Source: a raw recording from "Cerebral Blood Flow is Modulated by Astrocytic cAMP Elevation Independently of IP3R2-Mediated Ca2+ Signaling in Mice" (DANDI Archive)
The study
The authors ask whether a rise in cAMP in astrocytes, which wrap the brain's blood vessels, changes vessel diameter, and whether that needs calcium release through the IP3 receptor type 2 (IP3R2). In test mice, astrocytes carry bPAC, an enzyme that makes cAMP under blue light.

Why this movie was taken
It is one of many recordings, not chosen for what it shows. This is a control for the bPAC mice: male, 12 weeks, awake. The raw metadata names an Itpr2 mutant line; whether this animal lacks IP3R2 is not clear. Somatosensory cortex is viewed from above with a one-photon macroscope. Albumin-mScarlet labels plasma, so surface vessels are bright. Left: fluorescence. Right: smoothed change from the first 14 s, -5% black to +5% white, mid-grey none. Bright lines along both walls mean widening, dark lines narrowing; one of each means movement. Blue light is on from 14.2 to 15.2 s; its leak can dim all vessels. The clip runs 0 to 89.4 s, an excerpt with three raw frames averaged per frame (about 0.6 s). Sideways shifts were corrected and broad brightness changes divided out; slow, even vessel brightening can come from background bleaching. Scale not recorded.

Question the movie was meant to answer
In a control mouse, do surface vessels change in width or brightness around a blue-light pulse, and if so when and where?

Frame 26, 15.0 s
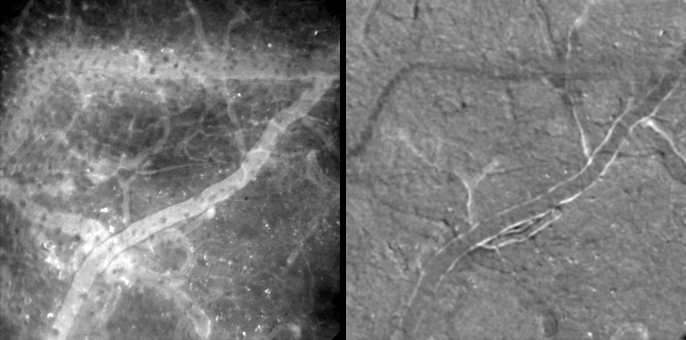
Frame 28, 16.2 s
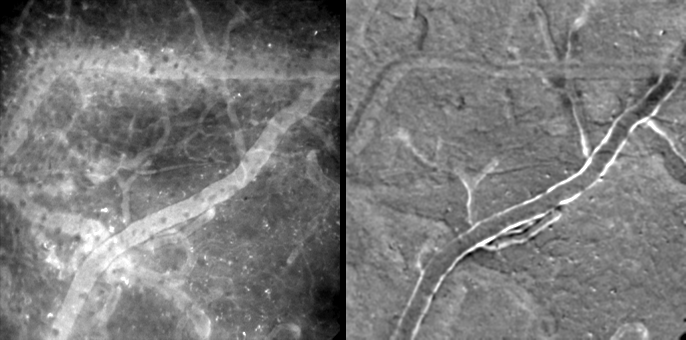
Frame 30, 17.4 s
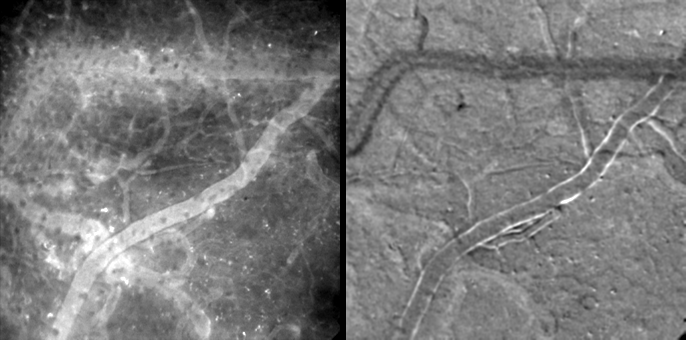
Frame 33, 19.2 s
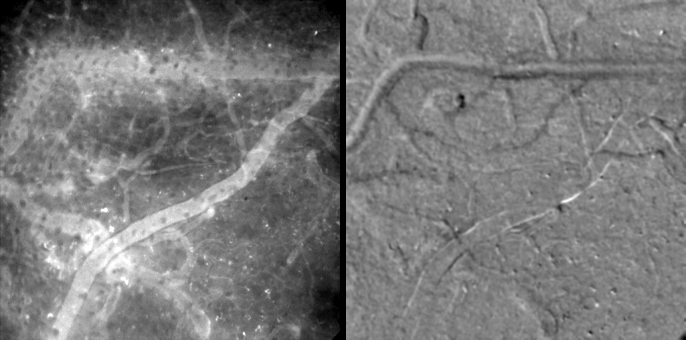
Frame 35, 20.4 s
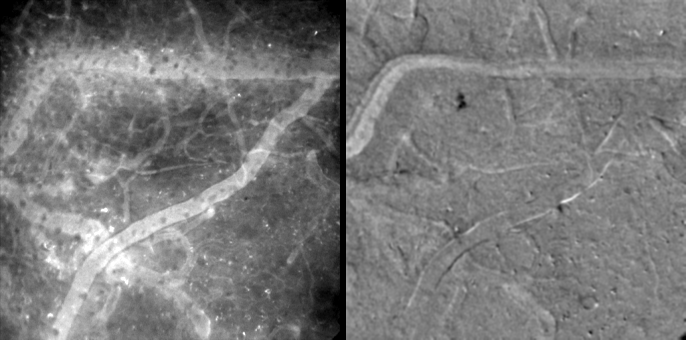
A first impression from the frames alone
Large arterial dilation around the blue pulse in a mouse without bPAC. Bright lines appear on both walls of the trunk by 15.0 s, strengthen to 16.2 s after the light is off, and are mostly gone by 18.6-19.2 s. The notes measure about 17% at peak, against 2-4% for the later spontaneous widenings. The vein shows no matched wall lines, so defocus alone is a poor explanation. Light-made astrocyte cAMP cannot be the cause here. Direct photorelaxation of smooth muscle and arousal from the flash both remain possible, and either would add to any bPAC response. The summary reports that a second recording from this animal also dilated while two other controls dilated weakly or not at all, so a difference between animals is possible.

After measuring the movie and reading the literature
Blue light alone widens brain arteries in control mice
In an awake control mouse a one-second blue flash was followed by a brief 17% widening of a brain-surface artery, as already published for similar control mice; whether the animal was startled or the light acted on the artery itself was not tested.

No test available here can say why the artery widened: eye shielding, anaesthesia or a record of behaviour would be needed. That it widened is clear. In this control mouse the main surface artery was unchanged at 14.4 s, 6% wider at 15.0 s, 16.5% wider at 16.2 s, when the blue light was already off, and 2.3% wider at 19.2 s. The lower-left vein did not widen; the blurred top vein reached 4.2%. The largest rise in 109 windows away from the pulse was 5.0%, against 16.8% at the pulse. Processing does not produce it: a simulated light leak changes width by 0.0%, and even a 4-px blur gives only 12.3% while destroying the sharpness that the real frame keeps. Averaging to 0.6 s blurs timing only.

Five of six recordings widened at the pulse: three of four control recordings (two of three control mice) and both bPAC recordings, with half-rise at 14.7-15.2 s and half-fall at 16.6-17.4 s. In one bPAC recording 7% of windows without light did as much. bPAC was not needed for this fast phase; these few recordings cannot say whether it adds to it.

I favour arousal by the flash, at about 65%. With arteries masked out, image motion rose in four of five responders and not in the non-responder, which had a similar leak and whose artery widened by 12.4% without light at 65.4 s, after motion. Evidence against is real. One control widened by 8.5% with no motion rise. In the four responders with a motion rise, only 2 of 22 later frames of comparable motion were followed by comparable widening, and none of 15 in the second recording of this mouse. So movement alone is not the driver, although arousal need not show as movement. Direct relaxation of arterial muscle by light stands at about 30%, held back mainly by one non-responding animal on one pulse with unknown light dose. Both may act.

The result is already known. PMC10487464, opened here, reports 17.9% arteriole widening to blue light in awake controls (14 arterioles, 5 mice) in a very similar preparation, suggests startle from seeing the light, and leaves a direct effect open. PMC5290324, opened in part, shows light-driven arteriole dilation in anaesthetised mice without an opsin. Only the shorter pulse is left as new. The source paper could not be found; its record lists control mice and startle as comparisons, so it probably covers this.

The first reader's observation and numbers stand, and both proposed causes remain open. The suggestion that animals differ rests on one of three control mice. In these recordings, early dilation in bPAC mice cannot be read as a cAMP effect without comparison with controls.

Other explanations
1) Direct photorelaxation of arterial smooth muscle (PMC5290324). For: arteries rather than veins, rise within about a second, no opsin needed, 378 responds without motion, and in 371 none of 15 motion frames without light brought a comparable widening. Against: 1 of 4 control recordings (383) had a similar leak and an artery able to widen yet gave only +2.3%. One animal and one pulse; dose at the vessel unknown. About 30% as main cause; as a contributor not excluded. 2) Focus, shift or leak artefact. For: embossed texture shows a real residual shift, and sharpness fell 2.4% in frame 25. Against: blur and offset simulations fail; both walls move outward; peak after light off. Under 2%. 3) Chance vasomotion. For: 383 and 365 reach 9-12% without light. Against: 0 of 109 windows match in main, 371, 378 and 353 each. Under 2%. 4) Astrocyte cAMP from bPAC: excluded by the control label, if the label is right.

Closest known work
PMC10487464 (opened, passages), nearest. Same: awake mice, thinned skull, albumin-mScarlet plasma, macroscope, somatosensory cortex, blue LED, controls without the opsin. Arterioles of control mice widened 17.9 +/- 1.2% (14 arterioles, 5 mice), not significantly different from opsin mice (14.5%); the authors attribute it to seeing the LED with startle-related activity and say a direct light effect cannot be excluded. Differs: 3 s, about 3 mW, response about 10 s; here 1 s and about 2.2 s at half height. Left as new: only the shorter pulse and the mixed motion comparison. PMC5290324 (opened, passages). Same: blue light widens surface arterioles without an opsin, veins unaffected. Differs: anaesthetised mice, optical fibre, direct action on smooth muscle. PMC4686123 (abstract only): light delivered in the brain can reach the retina and alter behaviour; no vessels.

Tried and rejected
Whole-panel SD and sharpness as a dilation measure: SD stays high after the pulse from brightening and residual shift, so widths were used. Right branch of the main movie: tracing jumped between vessels; dropped. Unmasked motion could be contaminated by the widening itself, so it was repeated with artery regions masked and contrast normalised; the pattern held, weaker in 371 (4.2 SD; 8% of other windows match). Motion as predictor of later widening: correlation 0.19 in main, 0.35-0.43 in four movies, 0.71 in 353; 0 of 48 above-threshold frames in 378, 34 of 89 in 383, where the threshold lies near baseline and so means little. Positive control for width: it finds the visible 353 dilation and the spontaneous 65 s dilation in 383. 'Only this mouse responds' was rejected: control 378 and both bPAC mice also widen.

